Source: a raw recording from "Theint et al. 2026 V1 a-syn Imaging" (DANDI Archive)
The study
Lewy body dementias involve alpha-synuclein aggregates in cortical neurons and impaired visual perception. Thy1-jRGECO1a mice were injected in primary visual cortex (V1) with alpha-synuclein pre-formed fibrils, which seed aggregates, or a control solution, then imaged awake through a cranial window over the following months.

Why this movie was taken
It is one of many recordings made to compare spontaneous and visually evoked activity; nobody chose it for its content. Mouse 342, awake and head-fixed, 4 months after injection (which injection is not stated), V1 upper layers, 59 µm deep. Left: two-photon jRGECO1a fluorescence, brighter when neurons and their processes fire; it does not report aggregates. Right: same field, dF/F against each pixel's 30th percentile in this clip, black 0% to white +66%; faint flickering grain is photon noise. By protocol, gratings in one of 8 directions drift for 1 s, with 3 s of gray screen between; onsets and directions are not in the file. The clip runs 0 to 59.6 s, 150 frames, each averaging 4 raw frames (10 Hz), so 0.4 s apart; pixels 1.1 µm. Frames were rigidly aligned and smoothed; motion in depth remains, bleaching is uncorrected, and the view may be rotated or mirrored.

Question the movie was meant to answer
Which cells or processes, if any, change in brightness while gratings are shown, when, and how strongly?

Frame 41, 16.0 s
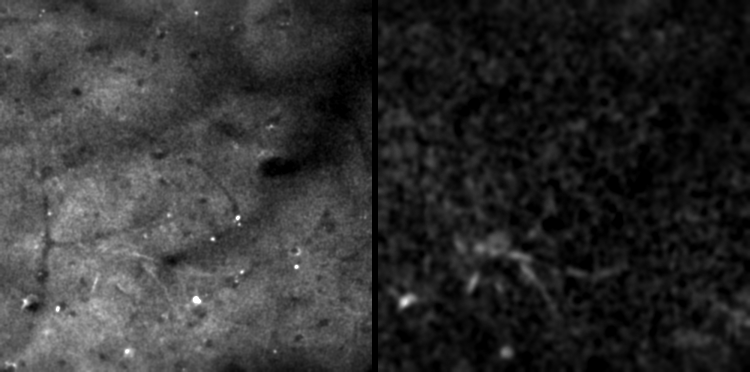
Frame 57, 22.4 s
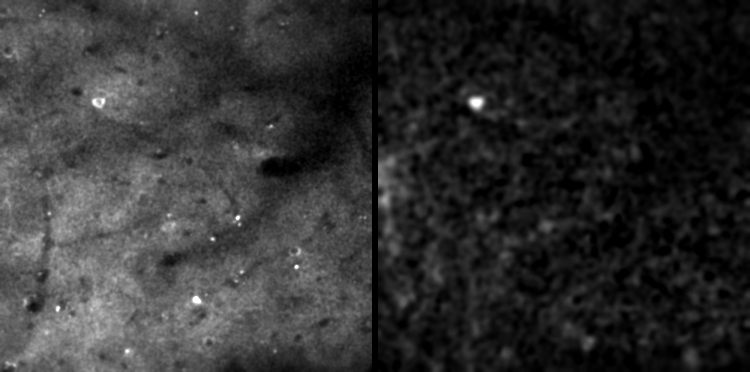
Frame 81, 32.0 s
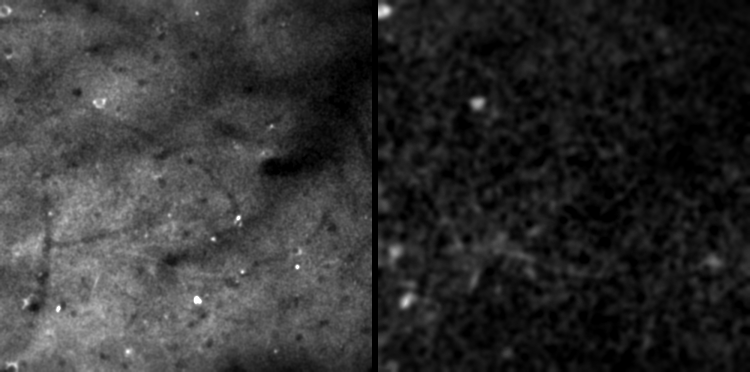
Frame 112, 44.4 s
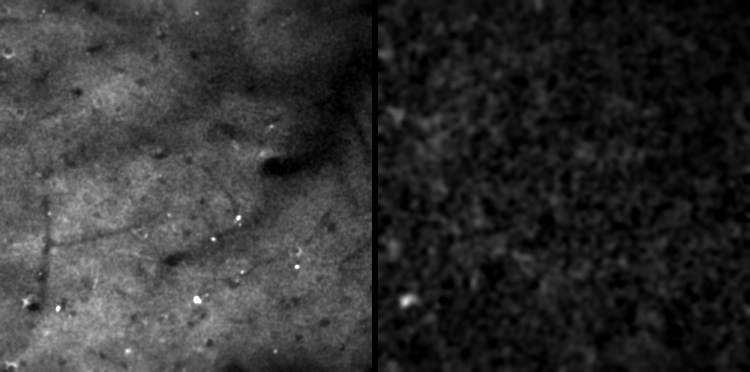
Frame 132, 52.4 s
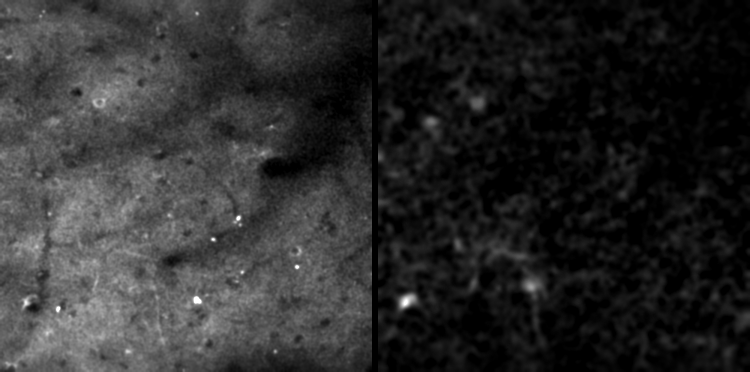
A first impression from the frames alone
The arbor fires off the beat without the neuropil or the vessel-side structure. At 30.4 s the hub and two or three limbs brighten clearly, about 2.4 s into the 4 s cycle, when earlier notes treated the arbor as quiet. The mid-field cell is bright, and the upper-left ring faintly so, in the same frame. Neuropil is low, and the kymograph shows the vessel-side structure dark. The familiar limbs therefore light without the field-wide lift, so the arbor has activity of its own and is not just the brightest part of a shared stimulus, arousal or movement signal. It could be a spontaneous dendritic or somatic event, or a late response to one direction, joined to the pair of cells that usually fires after it. Only one such event is clear in the sheets.

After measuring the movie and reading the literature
Part of a dendrite hub fires off beat
Once in a minute of recording, one side of the hub of a branching nerve-cell process in mouse visual cortex brightened clearly between gratings while its long main branch stayed dark, so only part of the structure, or another process crossing it, was active.

Two needed tests cannot be run: there are no stimulus times, so 'spontaneous' is untested, and no depth stack, so whether hub and limbs are one cell is untested.

Gratings appear every 4 s, and the arbor left of centre brightens with them: its limbs fire in 15 of 15 cycles, and 0.25 Hz is the field's strongest rhythm. The first reader saw the arbor light at 30.4 s, between beats, and concluded that it has activity of its own.

A real off-beat event is there, but in the hub. Its north-east half rises from 30.0 to 31.2 s, peaking at 16-18%, near its best on-beat level; 0 of 668 inactive discs match it. The image did not shift and the vessel-side structure is silent. Neuropil is not raised, though it rebounds from an 8% field-wide dip that makes the dF/F contrast look cleaner than it is. Static structure is slightly degraded, so a small change in depth is not excluded, and after neuropil regression the event is only about 2 SD.

The arbor as a whole did not fire. The long east limb stays at or below zero, where its usual share would be about 14%; south-west passes only at 30.0-30.4 s and south-east is marginal. Three off-beat hub episodes occur, at 30, 42 and 55 s, but only the first lacks vessel-side signal; the last may be an early response. So the clean case is 1 of 3.

Hub and limbs separate both ways: 3 of 24 bright hub frames have no limb, two of them this event, and limbs fire without the north-east hub in 2 of 15 cycles. I favour a second process crossing the hub (about 45%), with a trunk-restricted event in the same cell close behind (36%). A northern patch lights with the hub here and joins 0 of 15 beats, but its link to the hub is fragile: r 0.33 without this event, 0.18 without four further frames.

Could the imaging have made it? A single optical plane blends processes that cross in depth, which is itself the favoured account. Averaging four raw frames and smoothing blur timing and edges but would not create a 1.6 s local rise. The 60 s excerpt is 600 of 1500 raw frames, so rarity cannot be judged.

Nearest known work, PMC6974354, reports mostly global tuft signals, under 3% branch-specific, and fewer events toward the tuft. What is left is one more example. The partner cells keep their usual timing. No other movie has such an arbor (0 of 5), and the source paper could not be opened.

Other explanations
1) Same neuron, event confined to trunk or bifurcation with brief spread into one limb (about 36%). For: co-location; hub fires in 13 of 15 beats; south-west limb at 76-77; published soma-to-tuft attenuation. Against: hub near its maximum with east limb at zero; limbs without hub in 2 of 15 cycles.
2) Weak whole-arbor event below limb detection, the first reader's reading (about 8%). For: south-west and south-east slightly positive; template correlation 0.22-0.33 against quiet -0.085 (SD 0.128), limb-only 0.07-0.18 against -0.077 (SD 0.105). Against: usual ratio predicts about 14% in the east limb; observed -2.5% (quiet SD 1.2).
3) Trigger, overlapping all of these: late, offset or direction-tuned response. Untestable without onsets and directions.
4) Depth motion or baseline artefact (about 8%). For: follows a field-wide dip of 8-9%; static-structure correlation slightly low; residual-gradient correlation 0.23. Against: no shift, no inactive disc comparable (0 of 668), four-frame time course.
5) Spread from the mid-field cell (about 3%). Against: r 0.04 with the north-east hub, and no hub signal when the cell is bright at 18.0 s.

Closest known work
Nearest: PMC6974354 (opened), awake mouse V1 layer 5 apical tufts, gratings and darkness. Same: branches brighten together (r 0.92) with or without stimulus; branch-specific transients <3%, mostly near threshold; event frequency falls from soma to distal tuft, so trunk-only events are expected. Differs: sparse labelling, reconstructed neurons, GCaMP. Left as new: only one more example, in jRGECO1a and in a cell not identified; no new kind of event.
PMC6821494 (opened, passages): motor cortex; mostly global events, rare independent ones, more in layer 5 tufts; low detectability of single-spike events near the apical bifurcation. Other area, task and indicator.
PMC6181368 (opened, passages): Thy1-jRGECO1a lines, expression typically higher in layer 5 than 2/3.
PMC10860604, PMC10192216 (abstracts only): V1 apical dendrites versus somata over days; not this event.

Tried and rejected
- Distance-matched test of hub and northern patch: passes with the event excluded (0.33), fails with four more frames excluded (0.18). Second-process reading lowered.
- Regressing local neuropil: hub residuals 6-12% in 76-79 against a robust SD of 5.5, so only about 2 SD; the neuropil shares the beat, so high-passing with translated-mask nulls was used instead. The two measures differ in strength.
- Whole-arbor template: raised in 76-79, largely by the hub; not accepted as whole-arbor.
- Hub-to-limb ratio for the event (-74): denominator near zero, unused.
- Duplicate frames: none.
- Not possible with these files: full-recording search at 10 Hz, logged stimulus phase, direction tuning, depth stack.
- Offset-response literature: nothing specific enough.

